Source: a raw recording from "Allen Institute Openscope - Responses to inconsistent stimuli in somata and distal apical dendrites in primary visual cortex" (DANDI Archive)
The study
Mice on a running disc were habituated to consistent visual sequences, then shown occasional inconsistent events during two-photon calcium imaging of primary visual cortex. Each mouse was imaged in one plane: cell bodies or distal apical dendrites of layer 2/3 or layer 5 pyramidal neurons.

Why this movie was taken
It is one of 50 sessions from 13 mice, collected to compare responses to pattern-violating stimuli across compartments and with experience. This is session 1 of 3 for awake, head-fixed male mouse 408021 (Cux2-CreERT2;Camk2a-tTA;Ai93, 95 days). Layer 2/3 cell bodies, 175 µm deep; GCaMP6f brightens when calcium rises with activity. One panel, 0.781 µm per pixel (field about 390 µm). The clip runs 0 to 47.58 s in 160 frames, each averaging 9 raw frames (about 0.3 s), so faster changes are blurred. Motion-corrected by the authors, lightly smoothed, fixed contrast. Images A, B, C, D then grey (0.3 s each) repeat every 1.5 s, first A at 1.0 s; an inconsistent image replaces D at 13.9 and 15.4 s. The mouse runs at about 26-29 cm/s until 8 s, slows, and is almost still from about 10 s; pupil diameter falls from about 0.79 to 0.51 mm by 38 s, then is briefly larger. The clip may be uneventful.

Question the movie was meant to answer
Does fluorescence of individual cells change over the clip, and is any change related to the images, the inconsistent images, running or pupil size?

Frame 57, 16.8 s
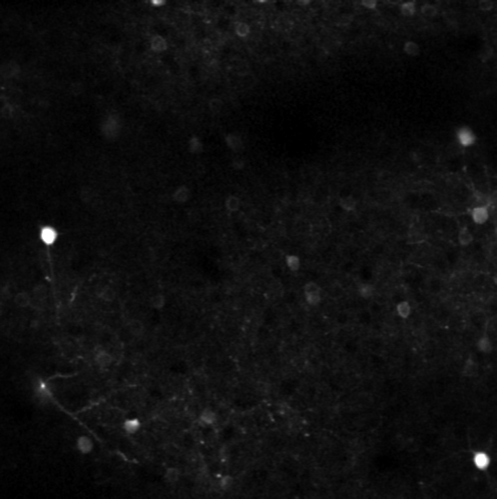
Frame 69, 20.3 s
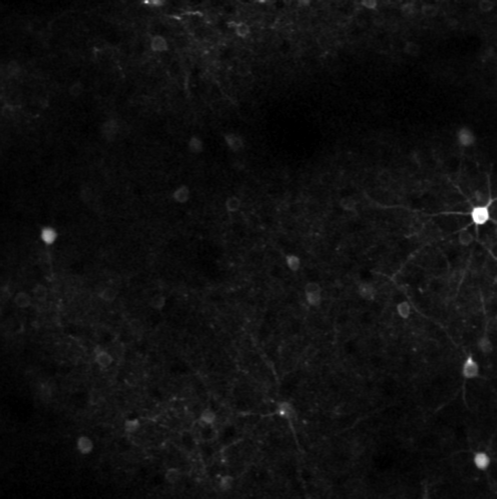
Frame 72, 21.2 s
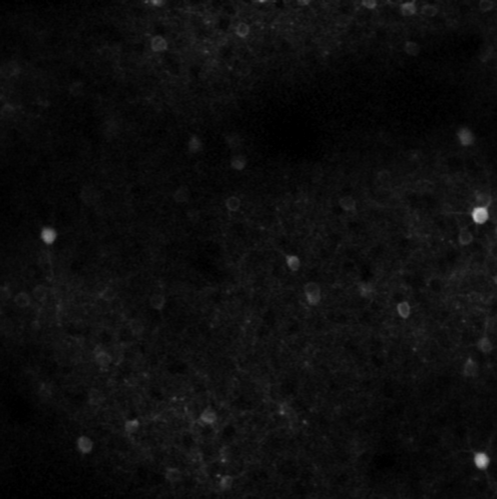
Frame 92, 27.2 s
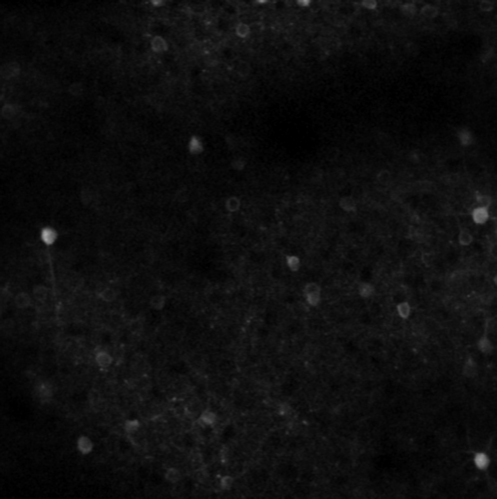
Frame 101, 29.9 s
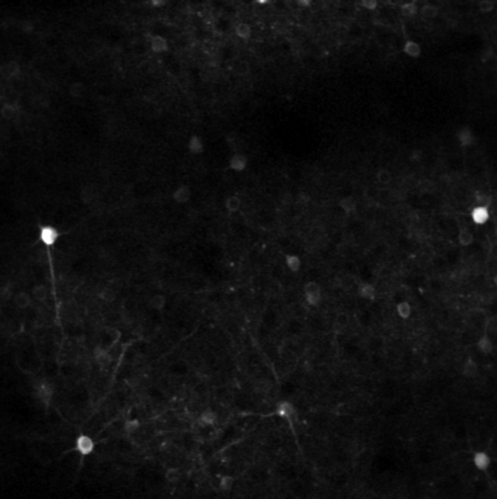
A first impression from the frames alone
Four separate neurons or arbors fall silent together for about 20 s and return within 2 s, while other cells burst mainly in that gap. Seen: the trio's middle cell stops after 16.5 s. The arched arbor and central spot are last lit at 15.6 s, and the lower-right soma only decays from about 17 s. The middle cell and arched arbor return in the same frame (37.4 s); the central spot and lower-right neuron return at 39.2 s. The right-edge neuron's main bursts (20.0, 27.5, 32.3, 33.5 s) and most events of the cell below the centre fall inside this gap. Inference: two loosely defined sets of cells may swap with internal state. The silence begins about 6 s after running stops, and the first return slightly precedes the reported backward movement and pupil widening, so locomotion alone fits poorly. Non-recurring orientations, chance among sparse cells, or a slow axial shift hiding thin dendrites could mimic it. The notes treat these silences one by one.

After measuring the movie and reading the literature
Several neurons pause together as arousal falls
In one mouse sitting still as its pupil narrowed, 11 of 42 tracked sources in visual cortex showed no new activity for about 20 seconds, more than expected by chance, but only 7 of the 11 came back and the cause was not tested.

The first reader claimed that four neurons or arbors fall silent together for 20 s while other cells take over. The decisive test, full-session traces with pupil, running and image orientation, could not be run. Two parts of the claim came out against it: one named unit is not silent, and silence followed by return is not in excess.

Three of the four named units are quiet. The middle cell stops after 16.2 s and returns at 37.4 s; the central spot after 15.6 s, returning at 39.2 s; the lower-right soma returns at 38.9-39.2 s but was saturated until about 17 s. Their largest steps in the gap reach only 0.18-0.32 of threshold. The arched arbor and the process beside the ring are one unit, and it lights at 27.8 s at about 30% of its largest event.

Across the field, 11 of 42 merged sources have no onset in the gap, where shifts predict 4.2; any-window p is 0.011-0.0195 over three segmentations. With population rate held fixed the expectation is 6.2, p=0.009. Without the nominated units it is 8 of 38 against 4.0, fixed-window p=0.026. Only 7 of 11 return, one doubtfully, and 4 never do. Silence with return gives p=0.13-0.34.

Evidence for an opposite set conflicts. Seven of 42 sources favour the gap: no excess against shifts that keep burstiness (9.6 expected), but an excess against a null that keeps population rate and ignores burstiness (2.9, p=0.006). I leave the swap unresolved.

The best explanation, at about 50%, is falling arousal after running. Onset rate halves as the pupil narrows and recovers at 37-42 s, and rate follows pupil in the same mouse next day. Against it, unit-level pupil coupling fails here (p=0.22), the rate fall is not significant without the nominated units (p=0.115), two other-mouse movies show no link, and the silence starts 6 s late. Joint silence is in excess in 0 of 4 testable movies, none with a comparable stop. The same-frame return at 37.4 s may reflect the sequence clock: the middle cell fires 0.1-0.5 s after A onset.

Averaging nine frames cannot create a 20 s pause but may hide isolated spikes; clipping hides some onsets; choosing one short excerpt could make ordinary quiet look special. Local structure at the bottom recovers before the silence ends, so axial shift fits poorly.

Nearest opened is PMC5030095, where 47% of excitatory V1 cells are locomotion-responsive. What remains new is one joint pause in one clip, cause untested. Passages read in the dataset papers do not report it.

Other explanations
- Chance selection among sparse, bursty cells: about 25%. For: silence-then-return is not in excess (p=0.13-0.34); the gap was chosen after looking; without the nominated units only a fixed-window p=0.026 remains. Against: all silent units beat shifts for the best window (p=0.011-0.0195).
- Stimulus timing and orientation: about 10%. For: the middle cell's onsets all fall 0.1-0.5 s after A onset (phase vector 0.80), the spot's mostly near C (0.71), so the sequence clock can align returns; pooled onsets are weakly locked (p=0.02). Against: patch positions are fixed all session and mean orientation is drawn from four counterbalanced values; missing one for about 13 sequences has probability about 0.02 if draws are independent. The middle cell responded in 7 of the first 11 sequences, so it is not narrowly tuned. Decisive test not possible: actual orientations were not available.
- Two sets swapping with state (the reader's reading): about 10%. For: with population rate held fixed, gap-preferring units are in excess (7 against 2.9, p=0.006). Against: with burstiness kept they are not (p=0.89), nor is the two-set score (p=0.32); no unit correlates with pupil below -0.35; the right-edge cell also burst at the start. A null keeping both burstiness and population rate was not run.
- Axial shift: under 5%. For: bottom structure falls to r=0.83 between 1-8 and 24-31 s, and the left also changes. Against: bottom is back to 0.98 by 31-37 s while the silence continues; mid-right stays at 0.99 or more; two silent units are bright somata still in view; the arch lights in the gap. No z-stack, so axial position itself could not be measured.

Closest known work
Nearest opened: PMC5030095 (by search terms). V1 layer 2/3, GCaMP6f; 47% of excitatory cells locomotion-responsive during visual stimulation. Same: cell class and a subset less active at rest. Differs: gratings, averages over periods. Left as new: only one instance of an approximately 20 s joint pause starting about 6 s after a stop.
- PMC9512619 (opened by search terms): brief fidgets divide visual cortex cells into active, phasic, depressed and neutral. Same: small movement recruiting a subset, as perhaps at 38-40 s. Differs: trial-averaged; no preceding joint silence in the passages read.
- PMC5289925 (opened by search terms): locomotion coupling of excitatory V1 cells is diverse (-0.30 to 0.81) and stable over 14 days. Differs: no time course after stopping in the passages read.
- PMC11093384 (opened by search terms): thalamic spiking follows pupil over seconds to minutes, also in quiescence; tonic spiking falls at locomotion offset. Differs: thalamus, spikes.
- PMC11015011 (not opened, abstract only): visually activated and inactivated neurons. Differs: stimulus-driven.
- PMC7318612 (not opened, abstract only): axial motion artefacts in behaving mice, the imaging rival.

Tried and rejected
- Four silent units: rejected; the arched arbor has an event at 27.8 s.
- Swap of two cell sets: not accepted; circular shifts against, rate-conditioned null for. Unresolved, not refuted.
- A purely uniform rate fall: does not fully explain the silence under the rate-conditioned null.
- Image drift, repeated frames, loss of static brightness: no support. The static-brightness median in a check was quantised and uninformative.
- Unit-level pupil coupling: not above shifts here, though it was in rec_15962791 (p=0.013).
- Other movies: detectors crashed on a sparse field; a check used a lower threshold and larger smoothing, so detectors differ between movies.
- Effect of processing: 9-frame averaging (0.3 s) and light smoothing cannot make a 20 s pause, but with GCaMP6f can hide isolated spikes, so 'silent' means no detectable event. Fixed contrast clips bright somata and hides lower-right onsets at about 12-17 s. Single-plane imaging can miss out-of-plane parts. Excerpting 47.6 s from a 70 min session could make an ordinary run of quiet look special; this cannot be excluded.

